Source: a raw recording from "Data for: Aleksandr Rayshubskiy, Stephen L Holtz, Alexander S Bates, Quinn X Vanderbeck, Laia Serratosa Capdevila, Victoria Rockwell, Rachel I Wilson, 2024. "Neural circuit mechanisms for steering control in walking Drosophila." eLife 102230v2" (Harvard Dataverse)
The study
The authors examine neural circuits for steering in walking Drosophila. This part of the deposit is volumetric two-photon imaging of the central complex: 177 trials of 60.5 s from four experimental and four control flies. File names suggest pump puffs (presumably ATP) meant to activate P-EN1 neurons through the channel P2X2.

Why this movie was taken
It is one control trial among many, not chosen for its content. The fly is inferred to be tethered on a ball, with GCaMP6f in E-PG compass neurons and a P2X2 transgene but no P-EN1 driver. No puff was logged; puff times are unknown. Top: green is channel 1 (inferred GCaMP6f), magenta the red detector (source unknown). Bottom: green dF/F of the same field, black-red-yellow-white for 0 to 2.0, relative to each pixel's 20th percentile, with the divisor floored in dim areas. The neuropil is not named (possibly the ellipsoid body seen obliquely) and may extend out of the field; scale and orientation are unknown. 250 frames, 0.2421 s each; each averages 3 volumes of 16 planes, so depths overlap. Spatially smoothed, no motion correction: brain movement can change dF/F. Faint mottling may be noise. Walking is not shown.

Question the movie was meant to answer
Without P-EN1-driven P2X2, where is the calcium signal in the imaged neurons, and does it change over the minute?

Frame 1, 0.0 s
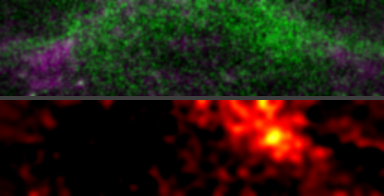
The neurons here are probably E-PG compass cells, whose neurites tile the ellipsoid body of the fly's central complex, each wedge standing for a heading. In other flies, recurrent excitation and broad inhibition are thought to hold E-PG activity in a single bump; the inhibition is attributed to ring neurons, Δ7 neurons or both, and their shares are still debated [PMC10353971]. P-EN cells shift the bump around the ring as the fly turns [PMC5440168]. In the experimental flies, ATP puffed onto P2X2-bearing P-EN1 neurons should push that bump artificially. This control lacks the P-EN1 driver, so any movement here should come from the fly's own turning, sensory input or network drift, barring leaky P2X2 expression or effects of the puff itself.

At the start the population is already asymmetric: calcium is raised in one broad sector on one flank of the arched neuropil, where GCaMP6f dF/F peaks at roughly 1.5, while the opposite flank, though it contains labelled neurites, sits near its baseline. That fits a single heading bump, with the silent side probably held down by inhibition. Scattered weak patches elsewhere are close to noise. One frame cannot show whether the bump is stable, and because the arch may continue out of view, a second active sector cannot be excluded.

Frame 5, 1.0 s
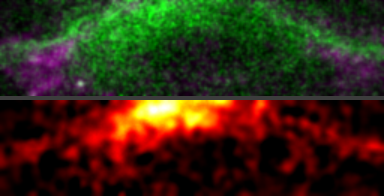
The heading bump is rotating: within a second, E-PG activity sweeps from the flank that was active at the start, over the crown of the arch, to the opposite shoulder. GCaMP6f dF/F first weakens and spreads toward the crown by 0.2 s, centres there by 0.5 s, then moves beyond it and strengthens until it reaches the display ceiling of about 2.0. Passing through neighbouring sectors argues for a shift around the ring rather than a jump to a distant heading. The red-channel landmarks barely move, so brain motion cannot explain the sweep.

The fly is probably turning, with its own P-EN cells exciting E-PGs just ahead of the bump while inhibition quiets those behind; the faint trailing signal may partly be slow calcium and indicator decay. In other work, bump amplitude grows with turning speed, which could explain the brightening. Without walking data or puff times, sensory drive or a puff effect remains possible.

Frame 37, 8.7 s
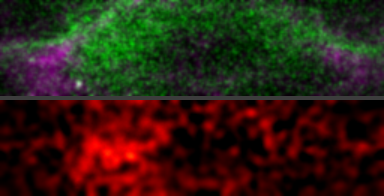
The E-PG bump does not settle on the side it reached in the first second; it travels back and forth along the arch and briefly crosses to the other side. It recentres on the crown by 1.7 s, moves down the new flank by 2.7 s and holds there until 4.9 s, with GCaMP6f dF/F near 1.5 at 3.6 s. By 5.3 s it is back near the crown, where it stays at the display ceiling through 6.1 s. It then crosses the crown and at 7.0 s spans crown and opposite shoulder. By 7.5 s only weak activity remains, but at 8.0 s it is strong again on the flank it had left, near 1.7, before fading there to a weak, broad patch by 8.7 s.

These reversals suggest turns in both directions, with opposing P-EN populations alternately pulling the bump. The late fade happens with little displacement, so excitatory drive probably fell, perhaps because the fly slowed. The thin lateral strand beside the active flank brightens and dims with it while the landmarks stay put; it is probably calcium in E-PG neurites, perhaps those running to the gall, rather than brain movement.

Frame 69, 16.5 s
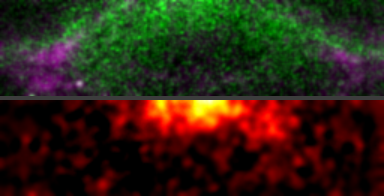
The E-PG bump leaves the flank where it had faded and swings repeatedly between the two sides of the arch. It is at the crown by 9.2 s, spreads onto the opposite shoulder by 10.0 s and strengthens there at 11.4 s. After a weak moment with traces on both sides, activity is back on the first flank by 12.4 s, with GCaMP6f dF/F near 1.2, yet by 12.6 s it is at the crown and opposite shoulder again. The sequence then repeats more slowly: weak everywhere at 13.4 s, on the first flank at 14.1 s, at the crown by 14.6 to 14.8 s, on the opposite shoulder from 15.3 to 15.8 s, and centred on the crown at 16.5 s, near the display ceiling.

Each flank falls close to baseline when the other is clearly active, which supports one bump maintained by inhibition. The fly is probably turning back and forth, its P-EN cells driving the shifts, although drift or sensory input could contribute. The swing at 14.1 to 15.3 s passes through neighbouring sectors over the crown. The exchange near 11.7 s does not show its route, because both sides are weak. The crown peak meets the field edge, so its true centre may lie beyond view.

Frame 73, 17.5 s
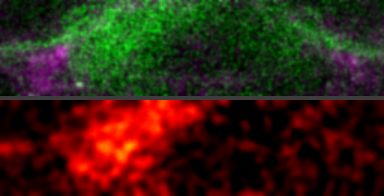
The E-PG bump rotates continuously from the crown onto one flank, leaving the shoulder that still carried weaker activity at 16.5 s. GCaMP6f dF/F first strengthens to the display ceiling near the crown by 16.8 s and edges toward the flank by 17.0 s. It barely moves until 17.3 s, then within one frame shifts down the flank, becoming broader and weaker, at roughly 1. The vacated shoulder is near baseline, so a single bump still fits. Together with the swing just before it, this passage carries the bump through neighbouring sectors from one shoulder, over the crown, to the other flank.

The uneven pace suggests a turn with a brief hesitation and then a faster shift, probably driven by the fly's P-EN cells. The broad final patch may blend old and new positions, because each frame averages three volumes and GCaMP6f decays slowly, so the drop need not mean weaker drive. The red-channel landmarks shift only slightly, too little to explain the rotation.

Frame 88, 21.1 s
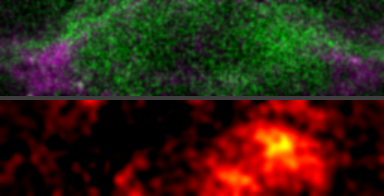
The E-PG bump first holds on the flank it had just reached, then rotates away along the lower side of the neuropil instead of back over the crown. GCaMP6f dF/F strengthens there by 18.0 s and stays high through 19.9 s, so the fly was probably keeping a fairly steady heading. By 20.4 s that flank has dimmed and activity peaks at the lower field edge. At 20.9 s weak patches lie on the lower edge below both flanks, and by 21.1 s the opposite flank is active, with a second patch at the lower edge that may be a trailing remnant, while the crown stays near baseline.

This continues the direction of the previous rotation, so from the shoulder it held at 15.8 s the bump has nearly completed a lap, and it fits a ring whose lower arc is dim and partly out of view. P-EN drive from a turn is the likely cause. The lateral strand fades as its flank loses activity, which fits calcium leaving neurites of those E-PGs; the landmarks do not shift.

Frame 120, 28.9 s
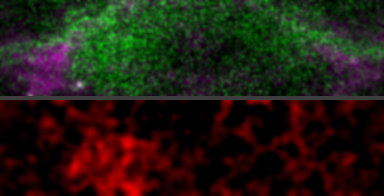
The E-PG bump now changes greatly in strength as well as position. It consolidates on its new flank by 22.4 s as the lower patch disappears, supporting the idea that the patch was a trailing remnant. It then fades there over about two seconds, until all visible sectors are near baseline at 24.3 s, and re-forms on the same flank from 24.5 s. By 25.0 s it extends to the crown with GCaMP6f dF/F at the display ceiling. It centres on the crown at 25.5 s, returns toward the flank by 26.2 s, and weakens to roughly 1 by 27.7 s with little further displacement. At 28.9 s this flank is near baseline, and a weak, broad patch lies on the opposite flank.

Fading and re-forming in one place suggests that excitatory drive fell and recovered while the stored heading was kept, perhaps as the fly slowed and set off again; an excursion through unseen wedges is less likely. The swing to the crown and back fits a small turn each way. The final switch probably reflects another turn, but its route was not resolved, and the landmarks stay nearly in place.

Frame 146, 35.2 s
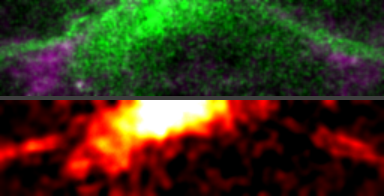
The E-PG network passes from a weak, poorly defined heading signal to its strongest activity of this interval. The bump lingers faintly on its flank through 29.9 s; activity appears weakly on the opposite shoulder at 30.9 s, and at 31.1 s traces lie on both sides. By 32.1 s one sector is active again, from the crown onto that shoulder, with GCaMP6f dF/F around 1.2, and it holds there at 33.0 s. By 34.3 s activity is weak again and back on the first flank. At 34.7 s it rises sharply at the crown, and by 35.0 s it passes the display ceiling there while both flanks are low. At 35.2 s the peak is still above the ceiling and a tail has appeared down the first flank.

The weak spell probably reflects low excitatory drive, perhaps a pause, though a peak in unseen wedges remains possible. The surge suggests renewed drive, possibly from a fast turn, and the tail is its leading edge, because that flank was near baseline a frame earlier. A puff effect cannot be ruled out. Both lateral strands brighten with the surge, while the landmarks hold still, so they probably carry E-PG calcium too.

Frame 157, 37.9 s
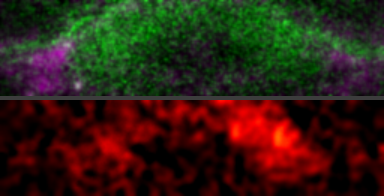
The E-PG bump rotates down one flank, pauses and reverses, then crosses the crown to the opposite shoulder. From the crown it reaches mid-flank by 35.7 s, with GCaMP6f dF/F near 1.8, and by 36.2 s it lies lower and weaker, touching the lower field edge at 36.4 s. By 36.9 s it is compact again and higher on that flank. At 37.4 s weak activity spans the crown and both shoulders, and by 37.9 s the opposite shoulder leads at about 0.8, while a fainter patch is growing again on the flank just left.

The reversal fits a turn one way and then the other, probably with opposing P-EN populations pulling the bump in succession. The spread at 37.4 s probably blends positions during fast movement with slow indicator decay, though weaker drive or a loosened bump is possible. The second patch at 37.9 s is not simply old calcium, because that flank had dimmed at 37.7 s before rising; the single bump may be loosening for a moment. The landmarks hardly shift, so brain movement cannot explain the exchange between flanks.

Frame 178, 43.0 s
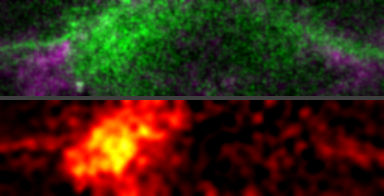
The E-PG bump alternates between the two sides while weak, almost disappears from view, then re-forms on the first flank. At 38.1 s two patches of similar strength lie on the flank and the opposite shoulder with little between them; by 38.4 s the flank leads, yet by 38.9 s it is near baseline and the shoulder is active again. At 39.6 s all visible sectors are near baseline, with faint activity along the lower side, and by 40.3 s the first flank is active, with GCaMP6f dF/F above 1. That hints at a crossing through the dim lower wedges, though weakening and re-forming remains possible.

The bump peaks there near 1.6 at 40.6 s, weakens to roughly 0.9 by 41.5 s, swings up toward the crown at 42.5 to 42.8 s and is back at mid-flank, near 1.4, at 43.0 s. The brief double patch suggests that a weak bump can lose its single peak when drive is low, although frame averaging could mix two quick positions. The later moves fit small turns in both directions. A puff effect remains possible. Landmark shifts are too small to explain the one-sided activity.

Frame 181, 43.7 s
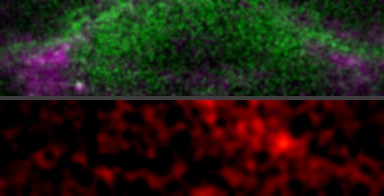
The E-PG bump collapses on the flank where it had just peaked, and weaker activity appears on the opposite shoulder. GCaMP6f dF/F there halves to about 0.7 by 43.2 s with little displacement, and by 43.5 s only weak activity is scattered over both sides. By 43.7 s the old flank is near baseline while the opposite shoulder reaches about 0.7.

The fall is about as fast as GCaMP6f can decay, so those E-PG cells probably lost their drive abruptly, through less excitation, more inhibition, or both. A quick turn that carried the bump over the crown would do this, and faint crown patches at 43.2 and 43.5 s are compatible with it, but no peak is resolved there. A jump, or weakening and re-forming as at 39.6 s, fits equally well. The lateral strands dim along with the flank while the landmarks keep their place and brightness, so calcium probably falls in the E-PG neurites as well, and a focus shift is not needed to explain the drop.

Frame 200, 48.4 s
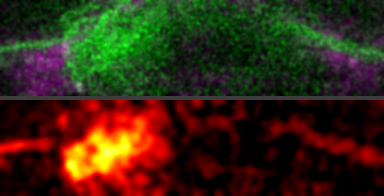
The E-PG bump fades from the opposite shoulder, reappears low on the flank where it had collapsed, and then surges there. The shoulder holds near 0.7 at 44.5 s, so this was more than a passing remnant, but by 45.2 s all visible sectors are near baseline. By 45.9 s GCaMP6f dF/F is about 1 near the lower field edge while the crown stays quiet, which favours passage through unseen lower wedges, though weakening and re-forming remains possible.

The signal then dips at 46.9 s, recovers low on the flank by 47.6 s, and climbs to mid-flank by 48.4 s at about 1.8. A small turn would shift it this way through P-EN input, while renewed walking could strengthen the drive; a puff effect remains possible. Both lateral strands sharpen and brighten at 48.4 s as the bump reaches mid-flank. They behave this way whenever that flank is active, and the landmarks show no consistent dimming, so the strands probably report calcium in E-PG neurites rather than a focus shift that inflates the peak. The quiet opposite flank fits a real, one-sided calcium rise.

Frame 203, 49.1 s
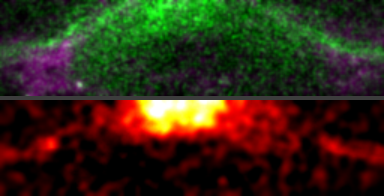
The E-PG bump rotates from mid-flank to the crown in under half a second, then nearly stops. At 48.6 s activity stretches along the flank with GCaMP6f dF/F around 1 and already peaks near the crown. By 48.8 s it is compact there at the display ceiling, and by 49.1 s it has shifted only slightly while strengthening. The flank empties to near baseline, leaving only a weak fringe toward the opposite shoulder.

This continues the climb from the lower edge that began at 47.6 s, so the fly is probably in a fast turn, with its P-EN cells exciting E-PGs ahead of the bump. The stretched stage probably blends positions with indicator decay, and the flank's roughly twofold drop per frame suggests abrupt loss of drive, helped by inhibition. The lateral strand beside the flank dims as the bump leaves, again following its E-PGs. The peak meets the field edge, so its centre may lie out of view; a puff effect remains possible.

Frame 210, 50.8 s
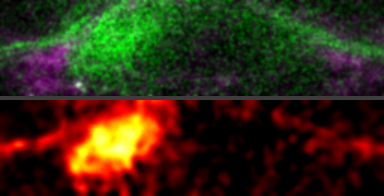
The E-PG bump reverses, drifting from the crown back down the flank it had just climbed, but more slowly and as one compact sector. By 49.3 s its leading side already reaches onto the flank and the weak fringe toward the opposite shoulder has faded. The peak then lingers near the crown through 50.1 s, with GCaMP6f dF/F at the display ceiling. At 50.3 s activity stretches down the flank, and by 50.8 s it centres mid-flank at about 1.7, leaving the crown weak.

The fly probably ended its fast turn and began a gentler one the other way, with the opposing P-EN population exciting E-PGs on the flank side while inhibition silenced those left behind. The lower amplitude fits slower turning, although the ceiling hides the earlier peak's true size. Drift, sensory input or a puff effect remains possible. The flank's lateral strand brightens again as the bump returns, and the landmarks stay nearly in place, so both fit returning calcium rather than movement.

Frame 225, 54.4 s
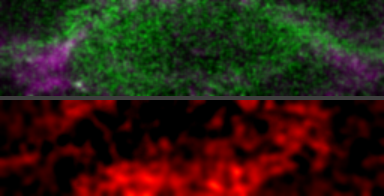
The E-PG bump holds mid-flank for about two and a half seconds, then leaves quickly along the lower side of the neuropil. From 50.8 to 53.2 s it barely moves, while GCaMP6f dF/F eases from about 1.7 to 1.2 by 52.3 s and recovers to about 1.7 at 53.0 s, so the fly was probably keeping a fairly steady heading while drive dipped and returned. By 53.9 s mid-flank has emptied and activity peaks at the lower field edge, near 1.4. At 54.4 s a weak band, about 0.7, runs along the lower side toward the opposite flank, whose shoulder is faintly active, while the crown is near baseline.

This route resembles the one at 20.4 s and strengthens the case for a ring that continues below view. A renewed turn, with P-EN cells pulling the bump onward, is likely. The band may blend successive positions with indicator decay, or reflect a weakened, loosened bump or a peak out of view. The flank's lateral strand dims as its flank empties, as expected if it carries those E-PGs' calcium, and the landmarks remain too nearly in place to explain the displacement.

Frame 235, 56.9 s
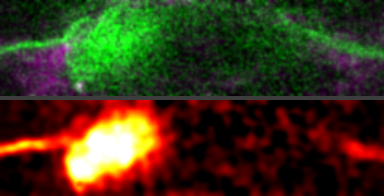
The E-PG bump briefly reaches the opposite shoulder, then reverses along the lower side of the neuropil and surges on the flank it had left. By 54.9 s the lower band has largely faded and that shoulder leads weakly, with GCaMP6f dF/F near 0.7, so the band at 54.4 s was probably the bump in transit. At 55.2 s activity reappears at the lower field edge below the first flank. It climbs to mid-flank by 56.1 s, near 1.7, holds through 56.4 s, then passes the display ceiling at 56.9 s with little displacement.

A turn one way and then back is likely, with opposing P-EN populations pulling the bump in succession, although the return's lower path is partly unseen. The late rise suggests stronger excitatory drive, perhaps faster walking; a puff effect remains possible. Both lateral strands brighten together with the flank, probably as calcium rises in E-PG neurites. The red-channel landmarks dim by only about 6%, far too little to account for a rise of more than half on the flank, and the near-baseline opposite flank also supports a real, one-sided calcium rise.

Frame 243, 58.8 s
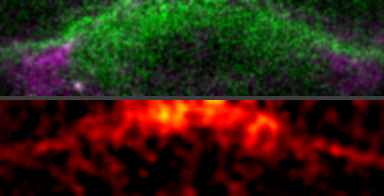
The E-PG bump holds its place on the flank for about a second, then rapidly loosens and moves over the crown toward the opposite shoulder. It stays near the display ceiling at 57.1 s, and a mid-flank dip at 57.6 s partly recovers by 57.8 s. Activity reaches further toward the lower edge during the dip, so the bump probably slid down the ring and back; the landmarks dim slightly at that moment, so a small focus change may add to it. At 58.1 s activity already leans toward the crown. By 58.6 s GCaMP6f dF/F has fallen to roughly 0.8 in a band from flank to crown, and at 58.8 s a broad arc near 1 spans the crown and opposite shoulder while the flank approaches baseline.

A fast turn, with P-EN cells exciting E-PGs ahead and inhibition helping silence those behind, probably caused this. The width may blend successive positions with indicator decay, but a weaker, less focused bump or a peak beyond the crown's field edge fits too. The red-channel landmarks stay nearly in place, so movement cannot explain the transfer; a puff effect remains possible.

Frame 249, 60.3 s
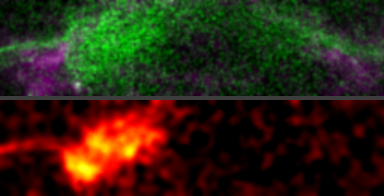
The E-PG bump turns back before settling on the opposite shoulder: it gathers at the crown, then rotates down the flank it had just left. By 59.0 s the shoulder is fading, and by 59.3 s activity is compact at the crown with GCaMP6f dF/F at the display ceiling. It stays there at 59.5 s, stretches down the flank at 59.8 s near 1.2, and by 60.3 s fills mid-to-lower flank at about 1.6, leaving the crown near baseline. The broad arc at 58.8 s was therefore a brief excursion or a loosened bump, not a completed transfer.

A short turn one way and then back, with opposing P-EN populations pulling in succession, is likely. The flank's lateral strand brightens as the bump returns, probably because neurites of the same E-PGs fill with calcium again; the landmarks hardly shift. Over the minute, E-PG activity mostly formed one mobile, variable bump without P-EN1-driven P2X2, although turning cannot be confirmed and a puff effect remains possible.

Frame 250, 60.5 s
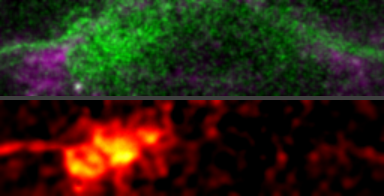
The E-PG bump has essentially stopped moving: it stays on the mid-to-lower flank where its rotation brought it at 60.3 s, with GCaMP6f dF/F still peaking near 1.6 to 1.7. The outer fringe toward the crown has dimmed somewhat, probably residual calcium and indicator decay in E-PGs the bump has just left, while the patchy change of peaks within it is no larger than frame-to-frame noise. The opposite flank remains near baseline, as expected if inhibition is confining activity to one sector.

The downward turn has therefore probably slowed or ended, though a quarter of a second cannot distinguish a held heading from a brief pause. The flank's lateral strand stays bright, as its neurites would if their E-PGs are still active, and the red-channel landmarks are nearly in place. The recording ends with the bump strong on one flank, neither fading nor settled into any lasting position that this movie can show.

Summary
E-PG neurons, the probable source of this GCaMP6f signal, hold a heading estimate as one calcium bump on a ring. In other flies, recurrent excitation and broad inhibition sustain the bump, and P-EN cells shift it during turns [PMC5440168]. Here activity began on one flank (0.0 s), crossed the crown to the opposite side within a second, and moved around for the whole minute. It crossed the crown repeatedly (6.1–8.0 s, 14.1–17.5 s), and at 19.9–21.1 s went along the lower side, back to the starting flank. It held still at times (18.0–19.9 s, 50.8–53.2 s) and reversed at others (49.1–50.8 s, 58.8–60.3 s). Its strength varied too: visible sectors were nearly quiet at 24.3, 39.6 and 45.2 s, yet dF/F reached the display ceiling at 35.0, 49.1 and 56.9 s. Once, at 38.1 s, two weak patches shared the signal. It ended strong on the flank opposite its start (60.5 s). Turning probably drove these shifts, but walking was not shown.

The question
The movie answers this partly. It clearly shows where visible calcium rises and that it changes: activity usually occupies one broad sector of the arched neuropil while the opposite side stays near baseline. Compare the starting flank at 0.0 and 21.1 s with the opposite flank at 43.0 and 60.5 s; at 54.4 s a weak band runs along the lower side. The red-channel landmarks move too little to explain these exchanges. So a mobile, variable signal does not require P-EN1-driven P2X2. In another trial of this fly, six logged pump pulses did not consistently strengthen or relocate the signal, whereas four in an experimental fly did both; in a second control fly, activity tended to fall after pulses. The movie cannot confirm cell identity, neuropil or a complete ring, exclude activity out of view, or separate turning from sensory input, drift or a puff effect.

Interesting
Bump strength changes partly independently of position: it faded and re-formed in place at 22.4–24.8 s and rose in place at 56.4–56.9 s. This could reflect walking speed or arousal adjusting excitatory drive. The strongest bumps were not the fastest moving, though frame averaging weakens fast ones. I am fairly sure of the change, less of its cause. Imaging the whole ring with ball tracking would test it.

Activity often broadens and weakens during fast transitions (37.4, 54.4, 58.6 s). The bump may loosen when input outpaces the network, but in other flies bump width does not change with turning speed [PMC5440168], so frame averaging and indicator decay are the likelier cause. Faster single-volume imaging, or a voltage indicator, during imposed visual rotations would separate these.

The thin lateral strand beside one flank brightens and dims with that flank all minute (correlation 0.9), as at 43.0 and 60.5 s, and stays dim when the other flank is active, as at 21.1 s. Landmark movement explains almost none of this, and the same coupling appears in another trial of this fly. It is probably calcium in E-PG neurites, perhaps those running to the gall. The other side's strand also rises with this flank rather than its own, which fits neurites crossing the midline. Confidence is moderate; single-cell labelling to trace the strands would test it.

